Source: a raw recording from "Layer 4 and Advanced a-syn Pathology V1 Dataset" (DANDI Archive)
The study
Alpha-synuclein preformed fibrils, which seed Lewy-like aggregates, were injected into mouse primary visual cortex (V1), and neuronal calcium was imaged there in vivo: layer 4 in Scnn1a-Cre:GCaMP8s mice at 3-6 months, and Thy1-jRGECO1a mice at 11-13 months to study advanced pathology.

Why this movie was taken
It is one of many runs, not chosen for its content. Live Thy1-jRGECO1a mouse 1235, V1, 12 months after injection; whether it received fibrils or was a control is not stated. Two-photon imaging of jRGECO1a, a red calcium indicator in excitatory neurons that brightens when they fire; it does not label aggregates. The run is labelled DG, read as drifting gratings; stimulus times are not stored. Left: fluorescence, fixed contrast. Right: dF/F in the same field against each pixel's 30th percentile, black 0% to white +29%; fine speckle is noise, embossed edges are tissue motion. Raw frames 388-987 of 1500 (10 Hz), four averaged per movie frame: 150 frames, 0 to 59.6 s of the clip. Frames are rigidly aligned and smoothed in time and space, so brief events are blurred; bleaching is uncorrected. Scale is not recorded; the view may be rotated or mirrored.

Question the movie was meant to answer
Which neurons in this V1 field, if any, change in calcium during the visual stimulation run, when, and how are they distributed?

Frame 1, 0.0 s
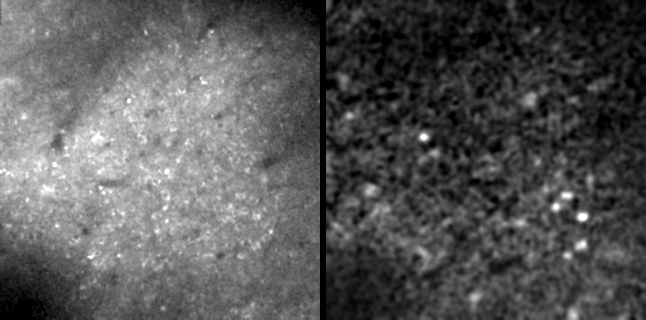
The system is a patch of primary visual cortex in a living mouse, where excitatory neurons embedded in a dense mesh of dendrites and axons carry jRGECO1a. When such a neuron fires, voltage-gated channels admit calcium, which binds the indicator's calmodulin domain and brightens it; pumps and buffers then clear the calcium over hundreds of milliseconds or more. In healthy mouse V1, many excitatory cells prefer particular grating orientations, and neighbours with different preferences are intermixed, so a drifting grating normally recruits a scattered subset. The run asks which cells respond here a year after injection, although neither fibril treatment nor aggregates can be read from this signal.

At the start, activity is sparse. About five compact sites form a loose group on one flank of the field and one stands alone nearer the centre, all well above their own baselines, while most surrounding tissue stays near baseline. Their compactness suggests cell bodies, but without a scale, thick dendrites cut in cross-section remain possible. Many steady bright puncta in the fluorescence view have no matching dF/F signal; some may be indicator trapped in lysosomes, a known jRGECO1a habit. Dark, elongated gaps are probably blood vessels. Whether a grating is on is unknown.

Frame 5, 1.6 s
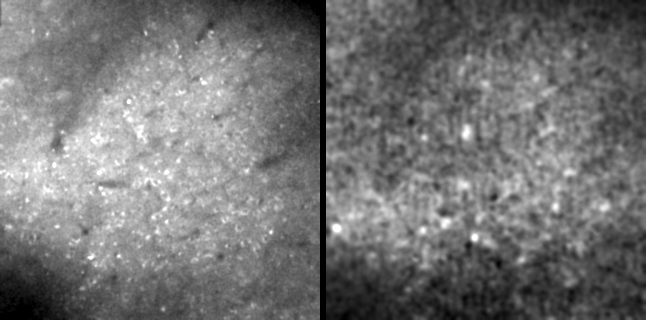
Activity passes from one sparse set of sites to another, then the signal rises across much of the tissue. The clustered far-flank sites and the lone one fade together over about 0.8 s. This fits calcium being pumped out and unbinding from jRGECO1a after firing stops or slows, although one cluster member stays modestly raised. As they fall, a few separate sites brighten: one near the lower margin and one at the edge of the near flank, opposite the cluster, from about 0.8 s, then one near the centre by 1.2 s. These are probably different neurons, or their processes, beginning to fire.

The broader rise starts in the lower band at about 1.2 s and reaches most of the field by 1.6 s, sparing the dim margins. It probably reflects calcium in the dense neuropil, as many axons and dendrites become active together through visual drive or an arousal change. The steady puncta stay in view and brighten by only a few percent, so a focal shift explains little of it. Without stimulus times, this one rise cannot be called a grating response.

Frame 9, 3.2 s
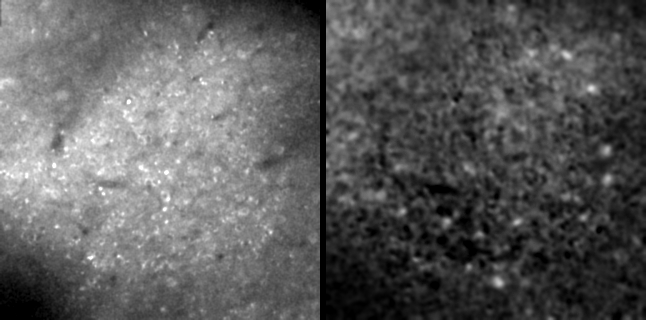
The broad rise proves transient and moves across the tissue. It peaks around 2.0 s, ebbs first in the lower band where it began, lingers in the upper part at 2.4 to 2.8 s, and is largely gone by 3.2 s. This order suggests that neuropil calcium rose and cleared at staggered times, perhaps as a spreading cortical wave or as visual drive reaching different retinotopic positions. A tilt in focus could also contribute: an elongated vessel gap falls well below its own baseline as the signal ebbs.

Individual sites follow their own timing. The central one fades by 2.0 s, while others brighten in the upper field, on the near flank and toward the far flank. One near the lower margin is strong at 2.4 to 2.8 s, when its surroundings are already falling, so local firing is more likely there than a field-wide shift. By 3.2 s, a few far-flank and upper sites remain raised, so the active subset keeps changing. One persistent lower site has a dark partner, suggesting motion.

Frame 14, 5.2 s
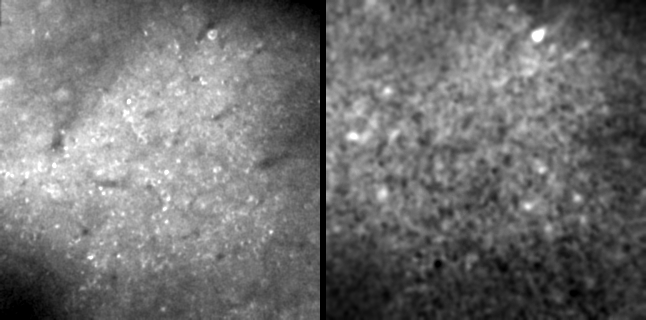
An active cell at the upper margin can now be identified as a neuron's cell body. Beside a vessel gap, its cytoplasm lights up as a ring around a dark centre, probably the nucleus, from which jRGECO1a is largely excluded. It rises at 4.8 s and is stronger still at 5.2 s, about 44% above baseline, probably because a burst of spikes adds calcium faster than it can be cleared.

Before that, the neuropil was quiet and activity was brief and scattered: a near-flank site is raised at 3.6 to 4.0 s, and one in the upper centre from 3.6 to 4.4 s, both gone by 4.8 s.

At 5.2 s a second broad rise fills the upper and middle tissue, with several near-flank and central sites brightening, but is weaker in the lower band where the first began. Neuropil recruitment therefore differs between episodes, which weakens the idea of one fixed travelling path. The elongated vessel gap brightens too, but it mostly carries scattered light from the tissue around it, so this says little about focus. Two rises cannot establish a grating rhythm.

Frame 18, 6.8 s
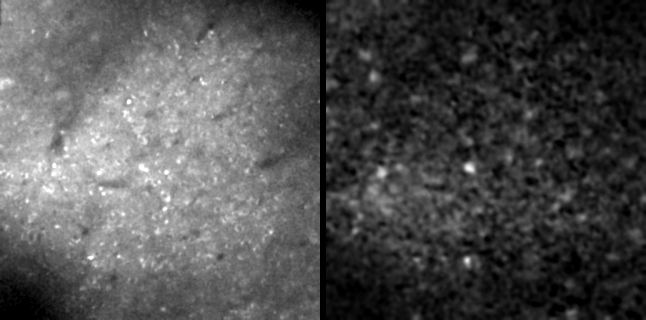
The second neuropil rise now runs its course in the opposite order to the first. It peaks at about 5.6 s as it spreads from the upper tissue toward the lower band, ebbs first in the upper field, lingers low on the near flank at 6.0 to 6.4 s, and is nearly gone by 6.8 s. Different inputs, or cortical waves with different origins, could reverse the order; a slow tilt of the tissue through focus is less likely but not excluded.

Several compact sites outlast the general rise. The central one strengthens to a peak around 6.0 to 6.4 s, and another near the lower margin stays raised from 5.6 to 6.8 s. Because their surroundings are falling, these are probably separate neurons or processes still clearing calcium or firing.

The ring-shaped cell at the upper margin fades in steps: about 44% above baseline at 5.2 s, 39% at 5.6 s, 21% at 6.0 s and 10% at 6.4 s. A decline over about a second fits calcium clearance after a burst, since in mouse V1 the jRGECO1a signal halves about 0.4 s after a stimulus ends [PMC4846379]. This supports the spike-burst reading of its rise.

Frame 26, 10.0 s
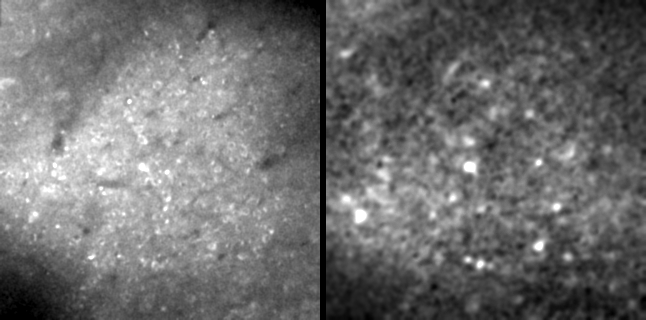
The cortex falls quiet, then one site fires almost alone before a third broad rise. By 7.2 s most tissue is near baseline. At 7.6 s a compact site low on the far flank becomes intensely bright, reaches about 80% above its baseline at 8.0 s, is still strong at 8.4 s, halves by 8.8 s and is nearly gone by 9.6 s. It also brightens in the fluorescence itself. Its isolation and staged decay make it the clearest case yet of a neuron, or its process, firing in a burst and then clearing calcium.

The neuropil rises faintly in the lower band from 8.0 to 8.8 s while the upper field stays silent, then lifts across most of the field at 9.6 s and further at 10.0 s. This resembles the first episode's low start. Other sites join: one near-flank site is active at 8.8 to 9.6 s but lost by 10.0 s, while the central one strengthens and a low near-flank body climbs to about 50% above baseline, probably a soma filling with calcium. A small displacement of the tissue accompanies the rise and may add a little to it. The broad rises so far are only roughly evenly spaced, so no grating rhythm is established yet.

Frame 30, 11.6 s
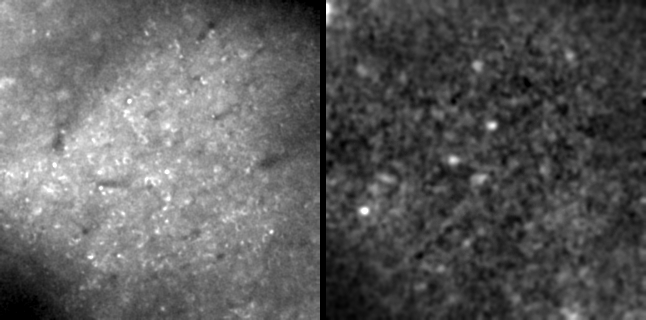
The third neuropil rise peaks around 10.4 s, lingers low on the near flank at 10.8 s and is largely gone by 11.6 s. It began low, like the first episode, but fades last in lower near-flank tissue, like the second, so a fixed travelling wave explains these episodes poorly.

The set of bright cells or processes changes abruptly. Between 10.4 and 10.8 s, the central site weakens sharply while the lower near-flank, far-flank and lower-margin sites fade or vanish. A new site appears near the centre at 10.8 s, another by 11.2 s, and both persist at 11.6 s. Calcium clearance and new firing could produce this turnover, but a vessel gap also deepens over the same interval, so the tissue may have moved slightly and exchanged some cells.

A site close to the lost near-flank one brightens from 11.2 to 11.6 s. It strengthens while the neuropil falls, favouring local firing. Its offset is many times larger than the tissue's sideways movement, so it is probably a neighbour rather than the same cell displaced.

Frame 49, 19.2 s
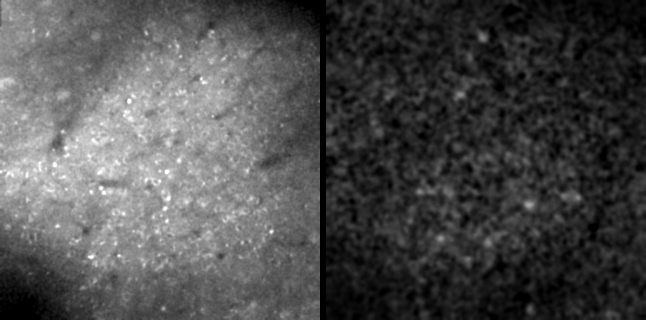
The cortex passes through sparse, shifting activity and a long lull before its neuropil brightens a fourth time. By 12.8 s the sites bright at 11.6 s have faded, and a different scattered set is active, three of them in upper near-flank tissue. By 14.0 s that set has mostly gone too. Such turnover fits short bursts in different neurons, each followed by calcium clearance.

The low near-flank neuron that flared at 10.0 s brightens again at 14.0 to 14.4 s and at 18.0 to 18.4 s, always in the same place, and returns to baseline in between. The site lit beside it at 11.6 s does not return. Three events about 4 s apart suggest that something regular, such as a repeating stimulus, drives this cell.

The neuropil is lowest in the lower band at 14.0 s, across the middle at 15.2 s and in the upper field at 16.8 s. Each state lasts around a second, far longer than the tenth of a second needed to scan a frame, so line-by-line scanning cannot make these bands; staggered input, or slow tilt, could. At 18.0 s the upper and middle tissue rises while an upper far-flank site flares; both have subsided by 19.2 s, leaving a few faint sites.

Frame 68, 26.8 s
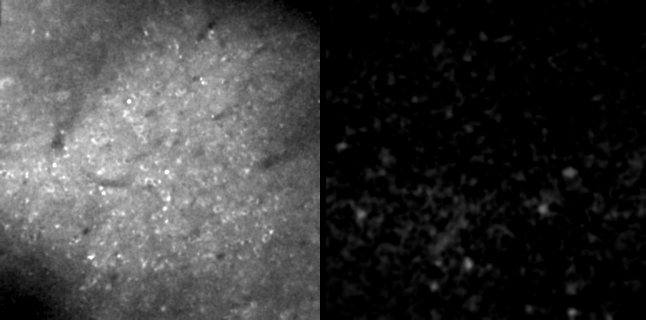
The cortex now shows a beat: broad neuropil rises return about every 4 s, and the low near-flank neuron fires with them. After the rise near 18.2 s, weaker ones crest at 22.0 to 22.4 s and at 26.0 s. The neuron flares to 46% above baseline at 21.6 s, when it shows as a bright body in the fluorescence itself, falls to baseline by 23.2 s, and rises again to 23% at 26.4 s. Such regular recruitment fits a repeating visual stimulus; in mouse V1, neuropil responds to drifting gratings even more reliably than single cells [PMC5519560]. Stimulus times are missing, so this is an inference.

Other sites take turns, not all on the beat: upper far flank at 20.4 s, upper centre at 21.2 to 21.6 s, then different far-flank sites at 23.2 and 24.4 s. The last flares in the lull between rises, in the place of a cluster member from 0.0 s. An oblique streak in the upper centre at 25.6 s could be an active dendrite or a displaced tissue edge.

The upper and middle neuropil falls to baseline at 24.4 s and again at 26.8 s. Steady puncta keep their brightness at 26.8 s, so the drop is mostly a real loss of neuropil calcium rather than defocus.

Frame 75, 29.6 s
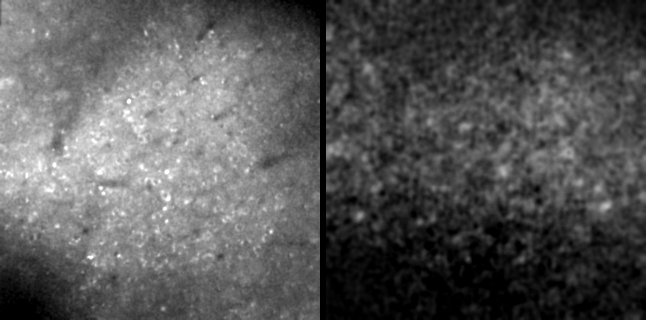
The cortex dips into a deeper lull, then its neuropil rises again, while two neurons or processes fire on their own schedules. At 27.2 s almost all tissue is at or below baseline, yet a site near the lower margin peaks, stays strong to 28.0 s and is gone by 28.8 s. A burst followed by calcium clearance fits, since the surrounding signal was falling as it strengthened. A second site, in the upper centre, appears by 28.0 s, is strongest around 28.4 to 28.8 s, weakens by 29.2 s and is lost in the rising background by 29.6 s.

The neuropil lifts faintly in the upper field at 28.0 s, then strongly through the upper and middle tissue by 29.6 s, sparing the lower band. This rise comes about 4 s after the one at 26.0 s, and the low near-flank neuron begins to brighten with it, so the beat continues. The steady puncta hardly change, so refocusing is at most a minor cause. A few compact sites and one small ring stand out at 29.6 s, perhaps active somata.

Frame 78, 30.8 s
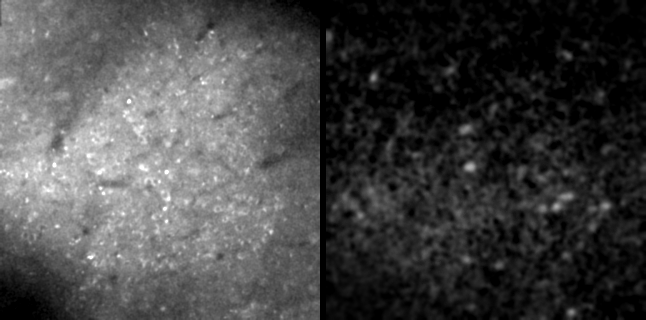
Several neurons fire in near-synchrony on the broad rise that crests at about 30.0 s, then quieten as it ends. Two compact central sites, another beside the lateral edge and the low near-flank neuron all strengthen by 30.0 s. The upper central site also brightens in the fluorescence itself, so it is probably a soma filling with calcium. Its lower neighbour lags, peaking at 30.4 s while the neuropil is already falling, which favours its own burst over a field-wide change. By 30.8 s the pair and the near-flank neuron have weakened, consistent with calcium clearance.

The small ring seen at 29.6 s strengthens at 30.0 s and fades by 30.8 s; its dark, probably nuclear centre supports a soma, but not necessarily a spike burst.

Upper neuropil collapses by 30.8 s while the lower band holds. Three adjacent sites appear near the lateral one as it does, and the steady puncta stay bright, so these are more likely cells firing after the rise than cells moved into focus. The near-flank neuron has now brightened six times at about 4 s intervals since 10.0 s, which makes repeated visual drive likely, though no stimulus record confirms it.

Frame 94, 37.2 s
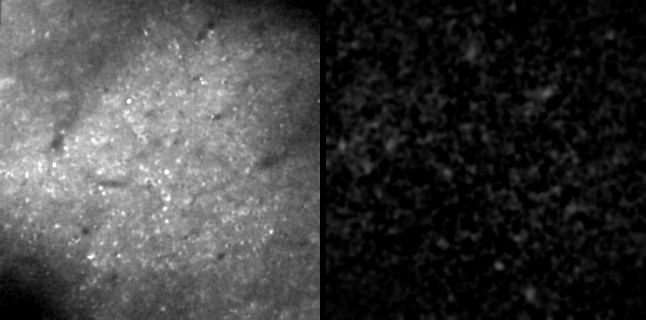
The cortex keeps firing in sparse bursts while its background signal moves from the lower tissue to the upper, then settles near baseline. A far-flank site is strong from 32.0 to 32.8 s and gone by 34.0 s, consistent with one neuron, or its process, firing and then clearing calcium. The central pair from 30.8 s has already faded. A near-flank site, faint at 35.2 s, flares in dark surroundings at 35.6 to 36.0 s and is lost by 37.2 s, so local firing is likely. Several upper far-flank sites also light up at 36.0 s, but within a raised band.

That raised band occupies the lower-middle tissue at 32.0 s, the upper half by 34.0 s and only the top by 35.2 s. The crest at 34.0 s falls on the 4 s beat but is weak, and the low near-flank neuron barely responds. Each band lasts too long to come from line scanning, so staggered neuropil activity, or slow tilt, is the likelier cause.

A lower-margin site recurs from 30.8 to 33.2 s and at 36.0 to 37.2 s. The second time it climbs to about 19% while its band is still near baseline, which favours local firing over a focus effect.

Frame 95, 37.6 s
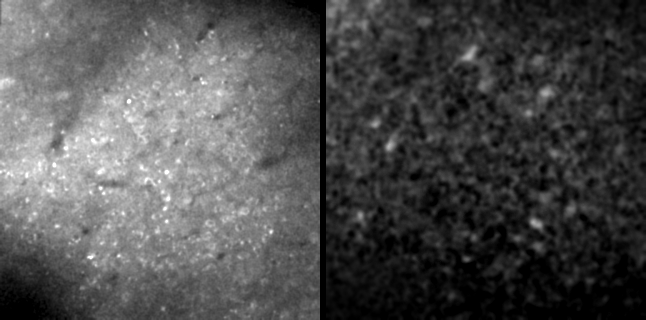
The cortex leaves its lull as upper and middle neuropil rises within 0.4 s and several scattered neurons or processes brighten with it. The rise arrives on the 4 s beat, two cycles after the one at 30.0 s. Sites already faint in the upper centre, on the near flank and in upper far-flank tissue strengthen, others appear beside the near-flank one and in the lower-middle tissue, and the low near-flank neuron fires again. This fits calcium entering a sparse set of cells during shared, probably visual, input, with the denser axons and dendrites supplying the weaker background.

The upper-centre site is elongated with a thin, tapering tail, so it is probably an active dendrite or a soma with its proximal process. It lies where the streak at 25.6 s did, and both appear on a rise, so recurrent activity of one structure is likely, though an embossed tissue edge remains possible.

The lower band brightens only slightly, and the lowest tissue not at all. The lower-margin site simply continues the decay it began at 36.8 s, as expected for calcium clearance. Steady puncta keep their brightness, so a depth shift is not needed to explain this pattern.

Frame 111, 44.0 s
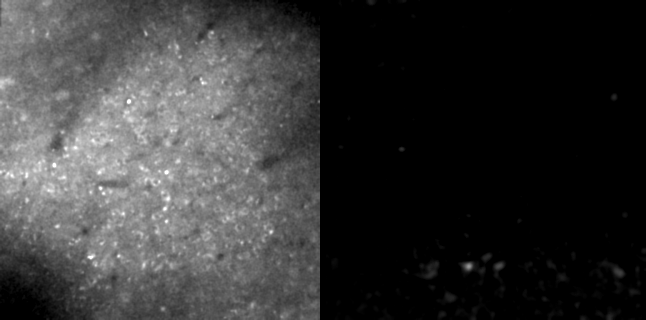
The cortex drops into two deep lulls, separated by a weaker neuropil recovery, while a few neurons or processes still fire. The rise crests at 38.0 s, when the low near-flank neuron reaches about 32% above baseline, and shrinks to upper tissue by 38.8 s, when new compact sites stand out near the upper centre and on the near flank; all are faint or gone by 39.6 s. This fits brief bursts followed by calcium clearance.

Most tissue then lies at or below baseline. A lower-margin site fires within this lull, strongest at 40.0 s, far-flank sites appear at 40.8 s, and a larger patch brightens there at 42.0 s as upper and middle neuropil recovers. That recovery is broadest at 42.8 s, one beat after 38.0 s but weak, and the low near-flank neuron does not join it. An upper near-flank corner site flares then, and another near-flank site at 43.6 s. Bleaching alone cannot explain the first lull.

By 44.0 s only the lower band and its cluster of sites remain raised. The vessel gaps look darker, but mainly because less scattered light reaches them: steady puncta keep their brightness, so the lull is mostly reduced neuropil calcium, from weaker shared input or arousal.

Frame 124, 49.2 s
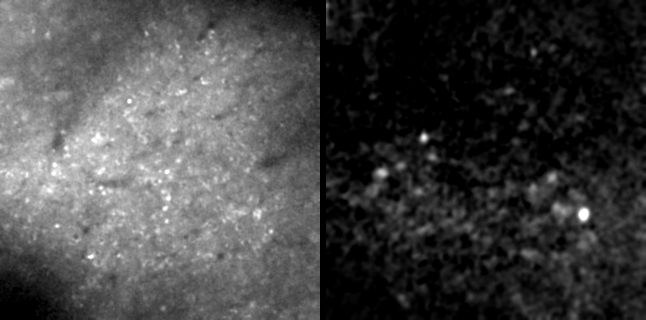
The cortex leaves its lull in two steps, and one neuron ends the interval with a strong response. Neuropil rises weakly by 44.8 s and lifts in upper and middle tissue at 45.6 s, close to the 4 s beat, while the lower band stays dark; the low near-flank neuron, silent on the last beat, fires with it at 46.0 to 46.4 s. Signal falls to near baseline by 47.6 s, leaving a recurring lower-margin pair. At 48.4 s a broader rise, off the beat, favours the middle and lower tissue, and scattered sites brighten on both flanks.

One lower-middle far-flank site, already raised at 48.4 s, flares to about 56% above baseline by 49.2 s and appears as a bright body in the fluorescence itself. It is probably a soma loading calcium during a burst, since it strengthens while much of the surrounding signal ebbs. Two other sites persist, the lone site of 0.0 s lights again near the middle of the near flank, and several lower ones are lost, so timing differs between cells.

The tissue moves sideways and steady puncta dim by about 6% at 49.2 s, so movement may account for some of this turnover.

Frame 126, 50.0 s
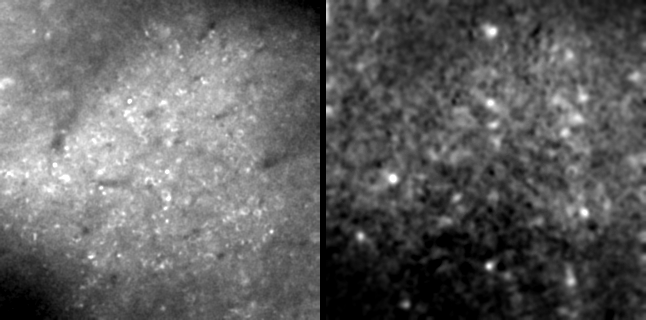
The cortex swings back into a broad activation, and calcium falls in the far-flank soma that flared at 49.2 s. That soma stays at about 56% above baseline to 49.6 s but has halved by 50.0 s, consistent with its burst ending and calcium being cleared, although the surrounding tissue is brighter.

Neuropil lifts through the upper and middle tissue within 0.4 s and strengthens by 50.0 s, on the 4 s beat, while the lowest tissue barely changes. Within it, an upper-margin site, one in the upper centre and a loose upper far-flank group brighten, probably as shared input, visual or from arousal, recruits a scattered subset. The low near-flank neuron that joined many earlier beats stays near baseline, so recruitment varies between cycles. Both other near-flank sites fade, and a bright one appears beside the lower of them; the gap between the two far exceeds the tissue's sideways movement, so it is probably a neighbour. That movement is among the largest of the minute, so it may still add to the change.

A lower-margin site strengthens while its band barely changes. This favours local firing there, so movement alone does not decide which lower sites appear.

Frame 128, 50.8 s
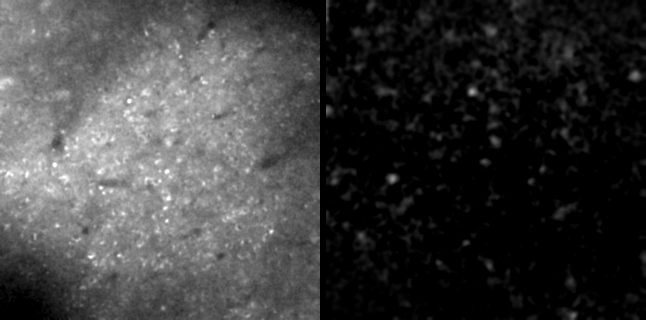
The cortex drops out of its broad activation within 0.8 s, in two steps. Neuropil falls moderately by 50.4 s, then collapses to near baseline or below across most tissue by 50.8 s, with only faint signal left in the upper field.

Individual cells do not all follow it. The far-flank soma that flared at 49.2 s is lost by 50.4 s, completing its decay, and the lower-margin site fades too, consistent with calcium clearance after short bursts. The near-flank site stays strong to 50.4 s before weakening. In the upper centre, one site fades while another just beside it emerges and still stands out at 50.8 s. Because both are visible at 50.4 s, they are probably separate neurons or processes.

The second step dims nearly everything together, yet the steady puncta have regained their usual brightness by 50.8 s, so the collapse is not a loss of focus. Withdrawal of shared input, followed by calcium clearance, explains it better.

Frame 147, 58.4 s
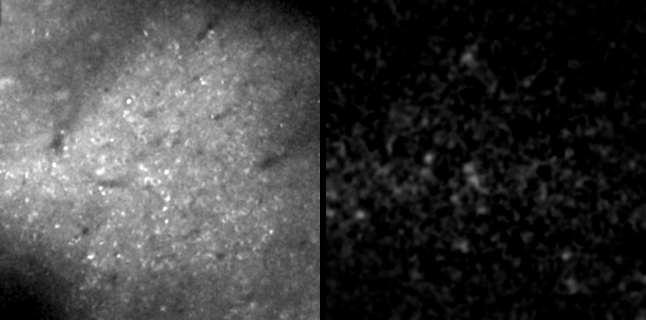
The cortex gives its largest single-cell response near the upper far-flank margin. A site only faintly raised at 50.8 s is intensely bright by 52.0 s, about double its baseline, where the fluorescence resolves a ring around a dark, probably nuclear, centre. This soma stays bright at 53.2 s, is still about 20% up at 54.4 s and reaches near baseline by 54.8 s. Because its surroundings remain dark at first, sustained or repeated spiking followed by calcium clearance fits better than a general focus change.

Other cells or processes take turns. Lower-band sites, including a lower-margin pair, brighten at 52.0 s, and one near the centre does so at 53.2 s. The low near-flank neuron flares to 36% at 54.0 to 54.4 s, also in the fluorescence itself. It drops to baseline by 55.2 s, fires briefly at 56.0 s, vanishes by 57.2 s and returns at 58.4 s.

Neuropil activity shifts from the lower band to a broad upper rise at 54.0 s, collapses to baseline almost everywhere at 54.8 to 55.2 s, and recovers weakly, first on the far flank at 57.2 s, to a crest at 57.6 to 58.0 s. Both crests fall on the 4 s beat, and the near-flank neuron fires around each, with its 56.0 s event an exception. Repeated visual drive is the likeliest source.

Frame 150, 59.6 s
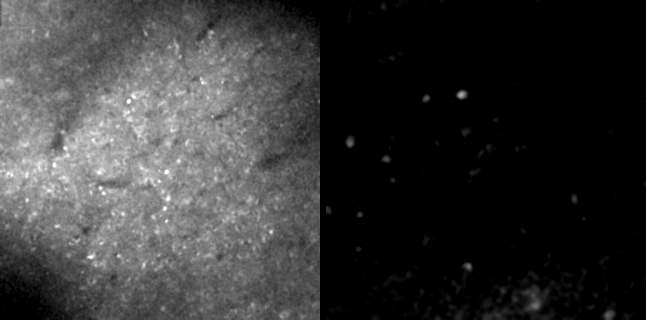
The cortex ends the clip in a deep lull broken by a few compact sites. Neuropil falls sharply by 58.8 s and is at or below baseline almost everywhere by 59.2 s; the central sites fade with it. The low near-flank neuron holds about 15% above baseline to 59.2 s against this fall and weakens by 59.6 s, supporting a separate burst and calcium clearance. A lower-margin site appears at 58.8 s, peaks at 59.2 s and then fades.

Upper-centre and near-flank sites emerge at 59.2 s, and another upper site by 59.6 s. The upper-centre one is still brightening, probably from local firing. The steady puncta keep their brightness, so these sites are more likely firing than moved into view, and the lull mostly reflects low neuropil calcium, deepened on this scale by bleaching. Only the lower band recovers, as in earlier lulls.

Across the minute, broad rises and many of the brightest sites keep a beat of about 4 s, while others fire between beats or only once. This is probably a response to a repeating visual stimulus, although no stimulus record confirms it; no effect of pathology can be established.

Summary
In this V1 field, excitatory neurons report calcium entry through jRGECO1a: spiking raises calcium faster than pumps and buffers remove it, and the signal falls after firing slows. Broad neuropil rises return about every 4 s, with crests near 2.0, 5.6, 10.4, 18.2, 22.2, 26.0, 30.0, 38.0, 42.8, 45.6, 50.0, 54.0 and 57.8 s and a weak one in upper tissue near 34.0 s. Small, scattered sets of cells or processes brighten with them, usually for about one to three seconds; others fire between rises. The low near-flank soma joins nearly every cycle from 10.0 to 30.0 s, and again at 38.0, 46.2, 54.2 and 58.4 s. The largest single events are a far-flank burst at 7.6 to 8.8 s, a far-flank soma at 49.2 s, and an upper far-flank ring-shaped soma that doubles its signal at 52.0 to 52.4 s.

Deep lulls come between rises, at 27.2, 44.0, 54.8 and 59.2 s. Steady puncta keep their brightness in these lulls, so loss of neuropil calcium explains them better than defocus; small tissue movement matters mainly near 10 and 49 to 50 s. Bleaching makes the later lulls look deeper.

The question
Largely, with one gap. Of 73 bright sites, 29 follow a 4 s cycle more closely than other periods. Most of these (21) brighten together with the neuropil rise; eight peak in roughly the opposite half of the cycle, including a recurrent lower-margin site. Both kinds are scattered. Only 1 of 56 sites does so in a spontaneous run from the same mouse, in a different field, whereas the pattern of active sites recurs at about 4 s in every gratings-labelled run examined. These cells are therefore probably driven by the repeating stimulus. The remaining sites fire on other schedules or too rarely to judge. Without stimulus times, the direction each cell prefers, and whether it answers grating motion or a change in screen brightness, remain unknown. Nothing here identifies a pathology effect.

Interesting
First, one far-flank site is active at 0.0, 24.4 and 48.0 s, about six cycles apart each time, and the lone site of 0.0 s returns at 49.2 s with a strong soma just beside that far-flank place. If grating directions repeat in a set order, these cells may share a preferred stimulus. The places are secure, but three events are few. Motion-corrected traces from the whole run, aligned to the stimulus log, would test this.

Second, neuropil differs more between upper and lower tissue than between flanks. Bands last a second or more, so scanning cannot make them; retinotopic position, staggered inputs or a tilted imaging plane could. Volumetric imaging with a calcium-insensitive marker, plus pupil and running records, would separate these.

Third, many bright puncta persist with little calcium change. jRGECO1a puncta in mouse V1 match the lysosomal marker LAMP-1 [PMC4846379], and alpha-synuclein could alter lysosomes, but any disease link here is speculation. Post-mortem LAMP1 and phospho-synuclein staining in fibril and control mice would test it.

